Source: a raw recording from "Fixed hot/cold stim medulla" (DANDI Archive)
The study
The authors image live larval zebrafish while the water flowing past them is warmed and cooled, to ask how neurons of the medulla represent hot and cold. Optical planes are recorded one after another, each during its own run of the same temperature sequence.

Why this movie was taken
It is one of many plane recordings, not chosen for what it shows, and may be uneventful. Fish 91, 6 days post fertilisation, nac -/-, Elavl3-H2B:GCaMP6s; plane index 6, aimed at the medulla, possibly including neighbouring regions. Each small spot is a neuronal nucleus, brighter when its neuron is active. One grey panel, 0-1068 s, 171 frames, each a 6.3 s average of 15 raw frames, so fast events are blurred. Pixels 0.893 µm; light smoothing, fixed contrast, no motion or bleaching correction; speckle is photon noise, the focal plane can drift, and the view may be rotated or mirrored. Approximate water temperature: 24.8 °C at start; 19.9 by 81 s; 24.2 by 109; 28.8 by 168; 31.9 by 226; held to 313; 20.4 by 411; 18.5 by 500; 24.2 by 552; 30.2 by 666; 31.3 by 739; 26.1 by 814; 24.5 by 873; 19.6 by 926; 26.7 by 1014; 25.4 by 1054; 27.4 at end.

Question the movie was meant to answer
Does the brightness of any nuclei in this plane change with water temperature, and if so, where and when?

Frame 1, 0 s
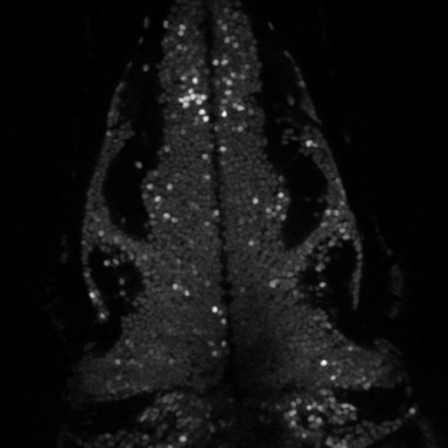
This is the hindbrain of a live 6-day zebrafish larva, probably with the narrowing caudal medulla at one end and the broad rostral hindbrain at the other. Two halves packed with neuronal cell bodies flank the midline. Because H2B tethers GCaMP6s to nuclei, the dark pockets enclosed by thin lateral cell strips are probably mostly neuropil, where axons and dendrites meet.

When a neuron fires, calcium enters and reaches the nucleus, so its spot brightens and then fades over seconds. In other work on larval fish, skin temperature is sensed by trigeminal and other somatosensory neurons, whose signals are relayed to hindbrain circuits that adjust swimming. The coming warming and cooling will test which medullary neurons follow heat, cold or the change itself.

At 24.8 °C, before the first cooling, most neurons are dim and a sparse minority are bright. The densest bright group lies in the caudal medulla, stronger on one side of the midline; others sit in the lateral strips, along the rostral midline and in cell clusters beyond the rostral neuropil band. These may be spontaneously active, already responding to the flow, or simply rich in indicator; one frame cannot distinguish these, nor show any temperature tuning.

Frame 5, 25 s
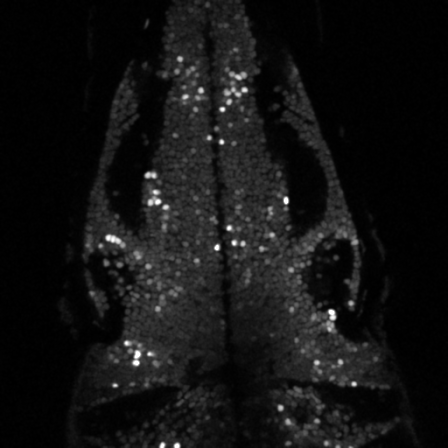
The focal plane is sinking or rising through the hindbrain for roughly the first 13-19 s: the lateral cell strips shorten and the neuropil pockets and rostral band change shape. Many of the nuclei that seem to switch on or off are therefore probably different neurons entering or leaving the plane. The one-sided bright group noted in the caudal medulla at 0 s is now heavier on the opposite side, so that asymmetry was not a stable property of the tissue.

From 19 to 25 s the anatomy holds still, so the changes are better evidence of firing. A few neurons beside the midline in the mid-hindbrain brighten, as does a cluster in one lateral wing of the rostral hindbrain, while the bright lateral medullary neurons and the short row in a lateral strip stay lit. Calcium is probably rising in small local groups. The water is still held near 24.7 °C, so these are not temperature responses; spontaneous or swim-related activity is the likelier source, and it shows that one wing can fire without a thermal stimulus.

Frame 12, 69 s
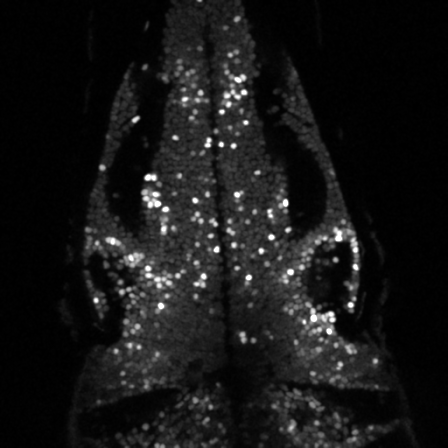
Neurons across the hindbrain are being recruited as the water cools toward 19.9 °C, the first activity here that plausibly relates to temperature. Until 38 s little builds up: the rostral-wing cluster and the pair beside the midline that had lit by 25 s fade again, which fits brief spontaneous or swim-related firing better than a thermal response.

By 50 s many more neurons are bright, and most stay lit or brighten further through 69 s. They lie scattered on both sides of the midline in the mid-hindbrain, around both rostral neuropil pockets, and more sparsely in the caudal medulla. A slight tissue shift between 38 and 50 s may have brought in some nuclei, including the small group near the rostral midline, but the anatomy then holds while calcium keeps climbing.

This gradual, bilateral rise suggests sustained drive, probably from cold-sensitive somatosensory input. Slow nuclear calcium would also smooth it. Cold itself, the falling temperature and cold-evoked motor activity or arousal remain inseparable until the water rewarms.

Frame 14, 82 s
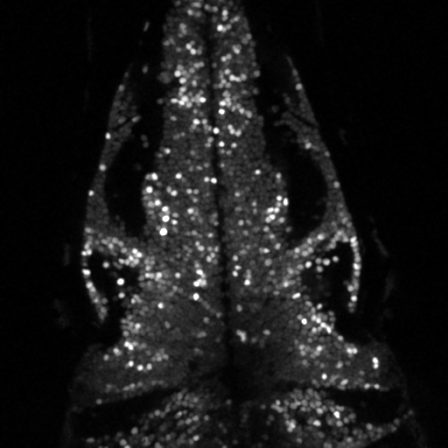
Neurons of the caudal medulla fire together as the water nears its coldest, about 20 °C. At 69 s the most caudal stretch is almost silent; by 75 s, near 20.5 °C, dozens of its nuclei are bright on both sides of the midline, while nuclei elsewhere keep their positions, so calcium has risen within about one 6 s average. Scattered mid-hindbrain neurons on one side and a few single cells in the lateral strips join at the same time.

This step is much faster than the build-up before it. A threshold for cold somewhere in the circuit could produce it, as could a burst of motor output, since in other work the caudal hindbrain contains many premotor neurons. Nuclei stay crisp throughout, however, so no vigorous struggle accompanied it.

By 82 s the plane has slid: the lateral strips are thinner and many individual nuclei differ, without the smearing that sudden movement would leave, so slow drift is likelier. Mid-hindbrain changes in this last step are therefore unreliable, but the caudal population still glows across the shift, so its activity was probably widespread in depth.

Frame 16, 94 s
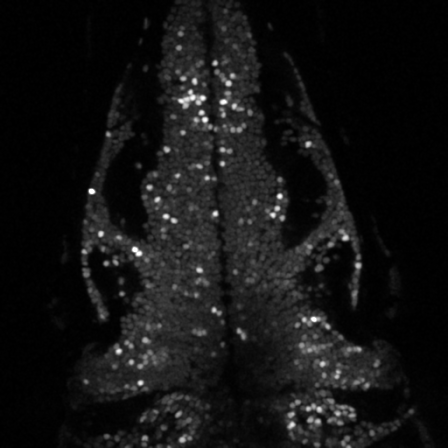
Calcium falls across most of the hindbrain as the water rewarms, from about 20 °C at its minimum to 22 °C by now. The tissue settles by 88 s after another small shift. From 88 to 94 s, many nuclei then dim in place in the mid-hindbrain, in the strips and in the most caudal medulla.

The caudal flash has largely gone by 88 s, when the water has risen only to about 21 °C. It could therefore be gated by the coldest water or be a brief motor burst; one episode cannot separate these. The broader fade fits loss of drive followed by slow clearance of nuclear calcium. It is well advanced before the water is back to its starting temperature, so these neurons probably need cold or falling temperature and not merely water below 24.8 °C.

Neurons flanking the midline just rostral to the silenced caudal end stay bright on both sides, as do small lateral groups in the mid-hindbrain, probably because their drive persists. A few cells rise against the trend: one mid-hindbrain neuron and a rostral pair beside the midline, plus one cluster beyond the rostral neuropil band. Warming, or a rebound after cold, could drive these, but a single episode cannot show tuning.

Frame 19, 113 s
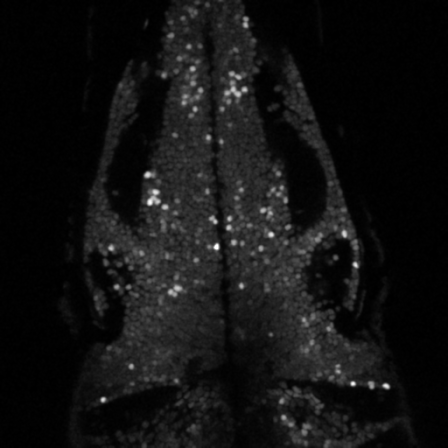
The broad activity keeps draining away as the water returns to about 24 °C. From 94 to 101 s the anatomy barely moves, and scattered mid-hindbrain neurons and the cluster beyond the rostral neuropil band dim in place, consistent with slow clearance of nuclear calcium after firing stops. The group flanking the midline in the caudal medulla, which seemed at 94 s to hold its drive, also begins to fade in part. Two neurons in one rostral wing rise against this trend, but too few to indicate warming responses.

From 101 to 113 s the plane shifts again: the lateral strips widen and the neuropil pockets are reshaped. The newly bright cells by the midline and at the caudal end therefore cannot be read as recruited by warming. Bright groups still occupy the caudal medulla and both lateral edges of the mid-hindbrain at the new depth. These regions probably contain active neurons through some depth, and activity there near the starting temperature argues against purely cold-driven firing.

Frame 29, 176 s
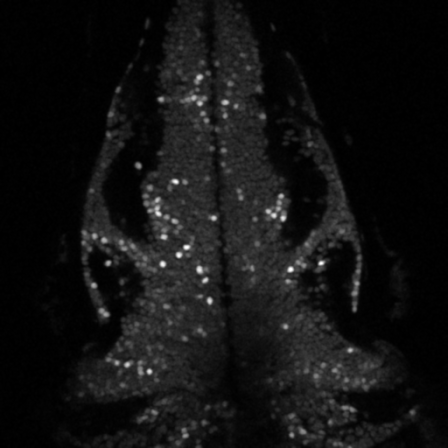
Neurons of the mid-hindbrain fire in a sudden bilateral burst late in this warming ramp, after warming from about 24 to 28 °C had recruited few cells. The plane wanders but closely matches its 113 s depth again at 157 s. There, the caudal medullary group, many midline cells and the row along the rostral neuropil band are dimmer than before, so calcium was still falling as the water warmed. The paired groups at the lateral edges of the mid-hindbrain dim but persist, suggesting ongoing drive.

By 163 s dozens of neurons between those groups and the midline have lit, with smaller gains caudally. Many nuclei look streaked, so the tissue moved during that average; with the abrupt onset, this favours a swim or struggle, perhaps provoked by warmth.

By 176 s, near 29 °C, the plane has shifted substantially, so the sparser pattern cannot show which neurons switched off. Bright lateral groups on both sides at this new depth probably reflect activity through some depth.

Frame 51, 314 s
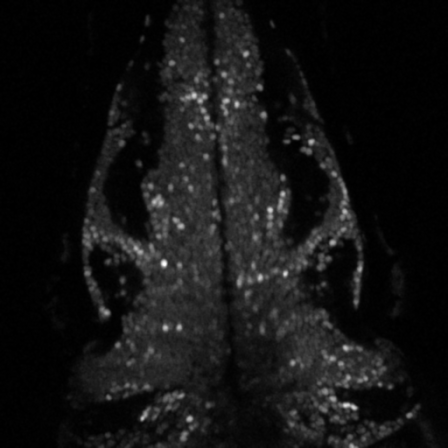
Hot water near 32 °C accompanies recurring broad activity rather than a steady plateau. By 220 s, as warming ends, many mid-hindbrain neurons on both sides of the midline carry raised calcium. By 245 s the pattern is sparser, at 270 s broader but weaker, and at 289 s sparse again. Because the tissue also shifts between these states, some of this alternation is different cells entering the plane. Nuclei at 314 s are stretched along the body axis, showing movement during that average; repeated swimming or struggling in the heat could explain both.

The best comparison is 245 with 289 s, when the same nuclei can be matched. Over this constant heat, scattered mid-hindbrain neurons and one rostral wing dim, consistent with adaptation or indicator decay after a burst. The lateral mid-hindbrain groups and part of the group flanking the medullary midline persist, so they have some drive in heat. They are nevertheless far sparser than at the first cold minimum, when several times more of each region was bright. A different focal depth accounts for some of that gap, but a drive that rises with cold probably contributes.

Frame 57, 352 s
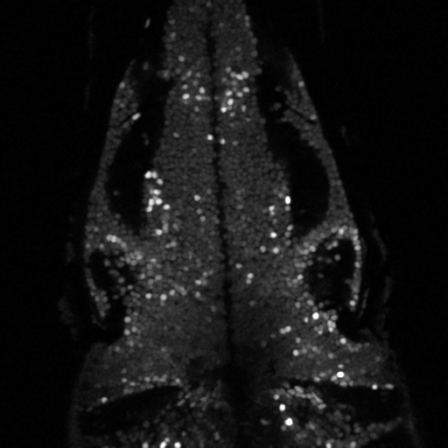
Cooling from the hot hold, to about 27 °C by now, brings selective activity changes instead of a broad hindbrain burst. The plane jumps away by 320 s, nearly returns by 327 s, then drifts to a new depth by 339 s. The cell cluster seen in one rostral wing only at 320 s is therefore probably a change of depth, as is most of the difference from 314 s.

From 339 to 352 s the same nuclei can be followed. Calcium rises in part of the group flanking the caudal medullary midline, most clearly on one side, and in a few neurons of the lateral mid-hindbrain and one rostral wing. Other neurons, including a pair beside the midline and one in that wing, dim in place.

The risers could be responding to cooling or released from suppression by heat. Spontaneous firing remains possible over only 13 s; continued cooling will test this if the plane holds.

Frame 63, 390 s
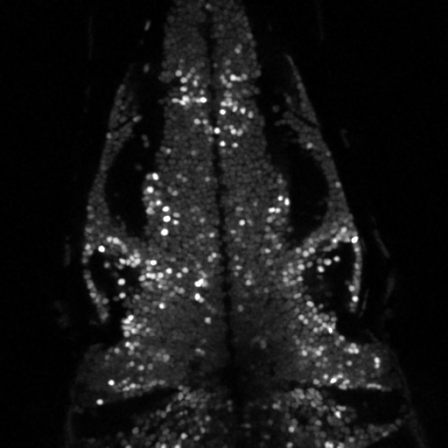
Neurons across much of the hindbrain are gradually recruited as the water cools from about 27 to 23 °C. The plane drifts slowly until about 371 s, so some new nuclei have merely entered it. From 377 to 390 s the anatomy nearly holds, and matched nuclei brighten in both rostral wings, beside the rostral neuropil pockets and in the lateral mid-hindbrain. The group flanking the caudal medullary midline also gains cells toward the mid-hindbrain, whereas the most caudal medulla stays mostly quiet, unlike its flash at 75 s.

This steady bilateral climb resembles the build-up at 50-69 s. Nuclei stay crisp from frame to frame, unlike in the hot water, so sustained sensory drive fits better than swimming or struggling. The climb is already under way near the starting temperature, so these neurons are probably responding to falling temperature or relief from heat, not to absolute cold alone, although arousal or residual drift could contribute.

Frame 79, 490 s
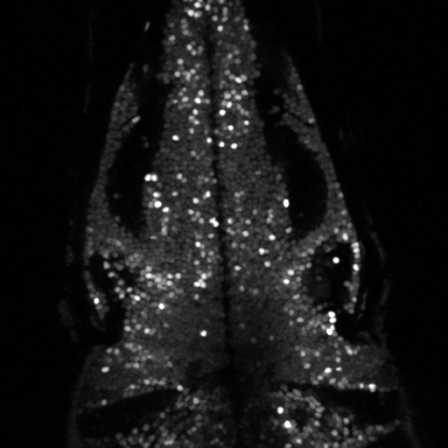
Neurons of the caudal medulla are recruited a second time by cold water, this time for longer. As the water cools to about 20 °C by 421 s, calcium first climbs in the lateral mid-hindbrain and both rostral wings, while the most caudal medulla stays quiet. By 440 s, near 19.8 °C, dozens of its nuclei are bright on both sides of the midline, and the region remains active through 490 s, near 18.7 °C.

These are largely the same caudal nuclei that lit at 75 s, at a similar temperature, and faded on rewarming. A circuit threshold near 20 °C, or repeated cold-evoked motor output, fits. Nuclei stay crisp, so any motor output did not visibly move the tissue.

Elsewhere the response adapts while the water is still cold. From 421 to 440 s, with the anatomy nearly still, matched mid-hindbrain nuclei bright in the cold already dim by about a tenth, though cooling has only slowed. The plane shifts by 459 s, so the thinner rostral and lateral pattern there is partly a depth change. From 459 to 490 s the anatomy holds: some lateral mid-hindbrain neurons dim in place, while scattered neurons nearer the midline brighten.

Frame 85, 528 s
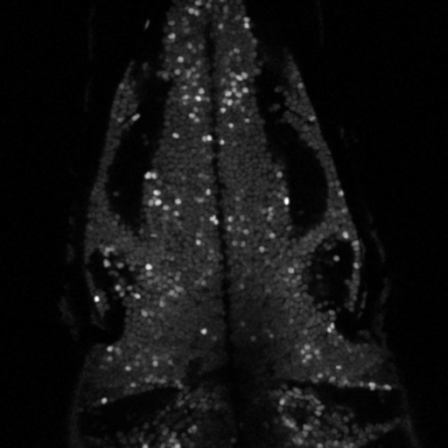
Hindbrain neurons lose calcium as the water begins to rewarm, from about 18.5 °C at 500 s to about 21.5 °C by 528 s. The plane holds apart from a small sideslip, so the same nuclei can be followed. Scattered mid-hindbrain cells, the cluster beside one rostral neuropil pocket, both rostral wings and the clusters beyond the rostral band start to dim around 503-509 s and are much dimmer by 528 s. The most caudal neurons hold out longer: they are still bright at 515 s, then fade at 521-528 s as the water passes 20-21 °C.

The mid-hindbrain decline starts while the water is still near 19 °C, colder than when the caudal cells were recruited. Rewarming therefore probably removes its drive early, suggesting sensitivity to the direction of change as well as to cold. The caudal end instead behaves as if gated near 20-21 °C. Slow indicator decay and the approximate temperatures limit both readings.

As at 94 s, the group flanking the midline just rostral to the caudal end and some lateral mid-hindbrain neurons outlast the rest. A small cluster in one rostral wing brightens by 528 s, too late to judge as a warming response.

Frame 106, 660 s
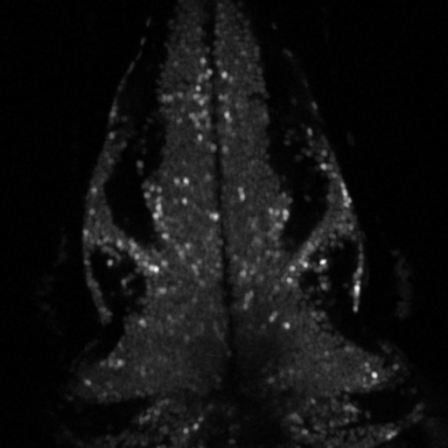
Most hindbrain neurons stay quiet while the water is held near 24.6 °C, from 552 to 627 s, and activity returns only once the next warming begins. The plane shifts by 553 s, then holds through 591 s. Most nuclei are dim, while some lateral mid-hindbrain neurons and a few flanking the medullary midline remain bright on both sides. One neuron near the midline flashes and fades by 572 s, and another brightens opposite it by 591 s, which fits brief spontaneous firing.

Neurons of one rostral wing then fire at 597-616 s while their counterparts opposite stay near baseline, and fade by 622 s. One lateral mid-hindbrain group also brightens by 616 s. The water is still near 24.7 °C, so these are probably spontaneous or motor-related rather than warm-driven. Scattered mid-hindbrain cells are dimmer than at 528 s, probably because their drive from cold has ended.

At 641 s, near 27 °C, nuclei smear, and by 647 s the lateral groups and many mid-hindbrain cells are brighter. By 660 s, near 29 °C, the plane differs greatly. The fish probably struggled or swam during warming, as it may have near 28 °C at 163 s.

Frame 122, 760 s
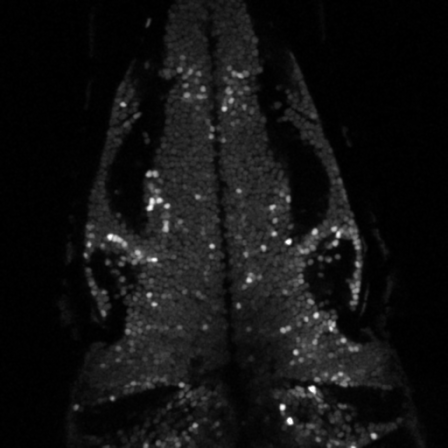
Neurons across the mid-hindbrain and medulla fire in a sudden shared bout as the water passes about 30 °C, the clearest heat-associated activity so far. Between 660 and 666 s dozens of nuclei brighten on both sides of the midline, beside the rostral neuropil pockets and down both sides of the medulla, and they look streaked, so the tissue was moving. They dim in part by 678 s, and many brighten again at 691 s, in similar anatomy. Abrupt onset, movement and repetition favour bouts of swimming or struggling provoked by heat, although direct sensory drive could be mixed in. The most caudal nuclei, which had lit together in the cold, do not light with these bouts, though they may lie at another depth.

The bouts have subsided by about 710 s. The plane shifts then but comes back close to its earlier depth by 741 s. Many of the same cells are dimmer, although the water is near its hottest, about 31 °C. They probably respond to warming or to the movement it provokes, or adapt quickly, rather than report steady heat.

At 760 s, early in cooling, the depth differs again, so the bright lateral and rostral groups cannot be read as cooling responses.

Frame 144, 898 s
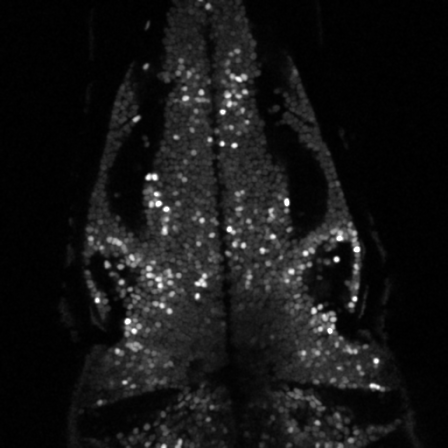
Neurons across the hindbrain are recruited by cooling for a third time, but only once the water falls below about 24.5 °C. As it cools from about 30 to 26 °C, few cells respond: by 785 s a handful near the midline brighten and most have dimmed again by 804 s. The plane slips around 829 s, and activity is still modest at 854 s.

The depth at 804 s is nearly regained by 898 s, when the water is probably near 22 °C. Dozens of matched nuclei are then brighter on both sides, in the mid-hindbrain, beside the rostral neuropil pockets and in the rostral wings. Much of the rise comes after 873 s, and the group flanking the medullary midline gains cells, while the most caudal medulla stays mostly quiet.

This resembles the recruitment at 50-69 s and 377-390 s, supporting cold-related sensory drive. Because comparable cooling from heat recruited so few cells, relief from heat, which I proposed at 390 s, looks insufficient. These neurons probably need cool, falling temperatures, though arousal or swimming could contribute.

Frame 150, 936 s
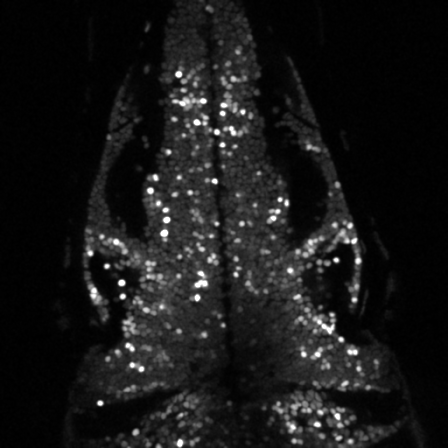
Cold-related recruitment keeps spreading as the water approaches its minimum, about 19.6 °C at 926 s, but the most caudal medulla stays mostly quiet. Until 917 s the anatomy nearly holds, and calcium climbs in place across the mid-hindbrain and its lateral groups, beside the rostral neuropil pockets, in the rostral wings and beyond the rostral neuropil band. This gradual strengthening, with crisp nuclei, fits sustained cold-related drive better than bouts of movement.

From 924 s the plane drifts slowly, reshaping the cell clusters around those pockets. The group flanking the caudal medullary midline becomes denser on both sides, probably through recruitment partly mixed with new nuclei entering the plane, while the mid-hindbrain stops gaining cells as the cooling slows.

Caudal-end neurons fired near 20 °C at 75 and 440 s, yet are still quiet at 19.5 °C now. Their threshold is therefore not a fixed water temperature; a lag, a probabilistic trigger or intermittent motor output could explain the delay. The water stays cold, near 19 °C, so no rewarming fade is expected yet.

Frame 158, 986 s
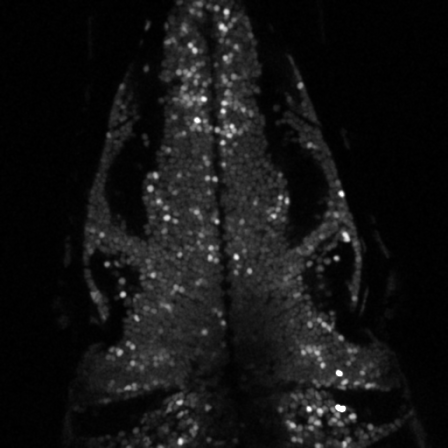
Neurons of the most caudal medulla fire for a third time in cold water, while the rest of the hindbrain adapts to it. The water is held near 19 °C until 973 s and is still only about 20 °C by 986 s. With the anatomy nearly unchanged from 936 to 942 s, dozens of caudal-end nuclei light on both sides of the midline. They dim by 955-967 s, although the cold is unchanged, then brighten together again at 973-986 s. Many are the same nuclei in both bouts, and no tissue smear accompanies either.

Bouts at every cold minimum support a trigger near 20 °C, and the pause shows that cold permits this firing rather than holding it on. Intermittent motor output or arousal could set the timing.

Meanwhile, matched neurons across the mid-hindbrain, along the rostral neuropil pockets and in the rostral wings dim steadily, losing about a quarter of their brightness by 973 s, before any rewarming. Their drive therefore adapts in constant cold, so it follows cooling more than cold itself. They dim further at 980-986 s as rewarming begins. One rostral-wing neuron and a few cells beyond the rostral band brighten against the fade, possible but unproven warming responses.

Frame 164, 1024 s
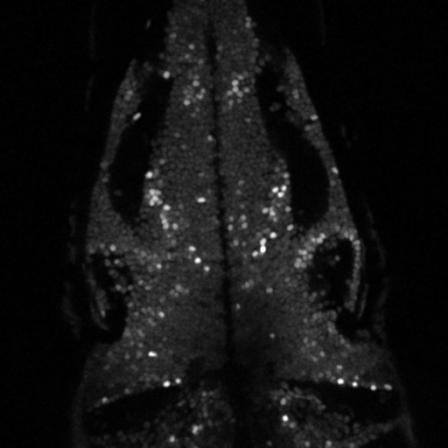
Caudal-end firing stops as rewarming takes hold, and the lateral mid-hindbrain groups then re-ignite on both sides with a swim or struggle. From 986 to 993 s the water warms only from about 20 to 22 °C and the tissue holds, yet the caudal-end nuclei dim together within one 6 s average, as nuclei also dim beside the midline and in the lateral groups. This again places the caudal trigger near 20-21 °C.

At 999 s, near 23 °C, nuclei smear into streaks, showing movement, and haze rises across the mid-hindbrain. Smearing spreads light without adding it, so this suggests many neurons firing, though a depth change could contribute. By 1005 s, near 25 °C, the lateral groups are brighter than at 993 s in similar but not identical anatomy. This resembles the burst at 163 s, but it begins at least 4 °C cooler, during the recording's fastest warming. Rapid warming rather than heat itself probably provoked it. The caudal end stays dark, so such movement does not light it.

The plane keeps drifting through 1024 s, so newly bright cells near the midline and along the rostral band cannot be called warming responses. Bright lateral groups through this drift probably reflect activity through some depth.

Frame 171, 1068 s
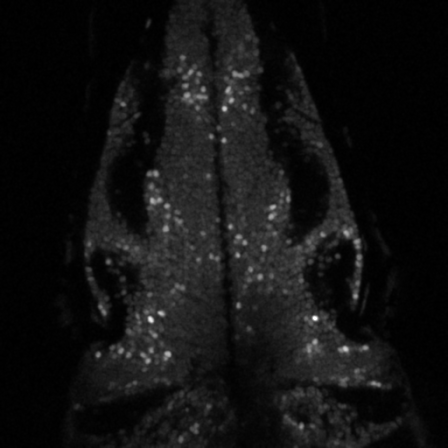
Neurons of one rostral hindbrain wing are recruited without their counterparts opposite, while the water stays mild, cooling only from about 27 to 25.4 °C. Matched nuclei hold their positions from 1024 to 1037 s, yet calcium climbs in a cluster of this wing from 1030 s. It is still raised at 1055 s, when the plane returns close to its 1024 s depth.

So small and symmetric a temperature change poorly explains one-sided firing, and the opposite wing fired largely alone around 600 s in constant water. In other work, populations in rhombomeres 1-3 alternate between sides with a period near 20 s and bias gaze and turning [PMC5608914], so these may be turning-related neurons, though the wings could be a different population. The opposite wing dominates by 1068 s, but large plane shifts at 1062 and 1068 s prevent calling this alternation.

Wing activity therefore cannot be read simply as cold-driven. Over the recording, the strongest temperature evidence is recruitment across the hindbrain during all three coolings, adapting in steady cold and fading on rewarming. Caudal-end bouts come only in the coldest water. Heat-related activity is mostly brief, with movement.

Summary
Neurons of the hindbrain probably receive temperature signals relayed from somatosensory neurons of the skin and help adjust swimming. Each spike burst raises nuclear calcium, which then clears over seconds, so the GCaMP6s signal lags and smooths firing. During each of three coolings, neurons of the mid-hindbrain, the edges of the rostral neuropil pockets, the midline medulla and the rostral wings were recruited on both sides, at 50-75, 358-421 and 873-923 s. Activity peaked as each cooling ended, declined while the water stayed near 19-20 °C, and drained away on rewarming, at 88-101, 509-528 and 980-993 s. The most caudal medulla fired in abrupt bouts only in the coldest water, about 18.5-20.5 °C: 75-82, 440-515, 942-948 and 973-986 s. Warming brought brief mid-hindbrain bursts with tissue movement, at 163, 641-647, 666 and 999-1005 s, spanning about 23-30 °C. One rostral wing fired largely alone around 600 s and the other at 1030-1055 s, in mild water.

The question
Yes for cold, unproven for heat. Among 48 frames at closely similar depth, spanning 18.6-29.4 °C, about a third of the nuclei that varied (138 of 396) were reliably brighter in colder water, and 11 in warmer water. They lie throughout the plane, from the caudal medulla to beyond the rostral neuropil band, so cold recruitment is widespread rather than confined to one nucleus. A good matched pair is 791 s, near 27.7 °C and sparse, against 898 s, near 22 °C and widely active. The three rises recur at the same times in three other planes of this fish. The response follows falling temperature as well as cold, because matched neurons dimmed by about a quarter at constant 19 °C between 936 and 973 s. Colder tissue may also slow calcium clearance. In water near 31-32 °C the plane sat mostly at a different depth, so warm-tuned neurons there could not be compared with cooler water. Without behaviour, sensory drive cannot be fully separated from arousal or fictive swimming, but tissue smears came only in warm or warming water, never during the cold recruitment.

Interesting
1. Neurons at the caudal end of the medulla fired together at each cold minimum, largely the same nuclei each time, paused at 955-967 s in constant cold, and fell silent once the water passed about 21 °C. They stayed dark during the movements that warming provoked. They may be a population that cold makes ready to fire in bouts. Confidence in the link with cold is high, in its role low; slow ramps around 20 °C with motor-nerve recording would separate a sensory threshold from motor output.

2. Rapid warming, rather than heat alone, may trigger struggling: the strongest smear came at 999 s near only 23 °C, during the fastest warming, and smears recurred then in three other planes of this fish. Confidence is moderate; varying warming rate from the same starting temperature, with tail recording, would test it.

3. Each rostral wing fired largely without the other in mild water, possibly reflecting turning circuits that alternate between sides. Confidence is low, from few episodes; long constant-temperature imaging at stabilised depth, with motor recording, could show whether the sides alternate and predict turns.

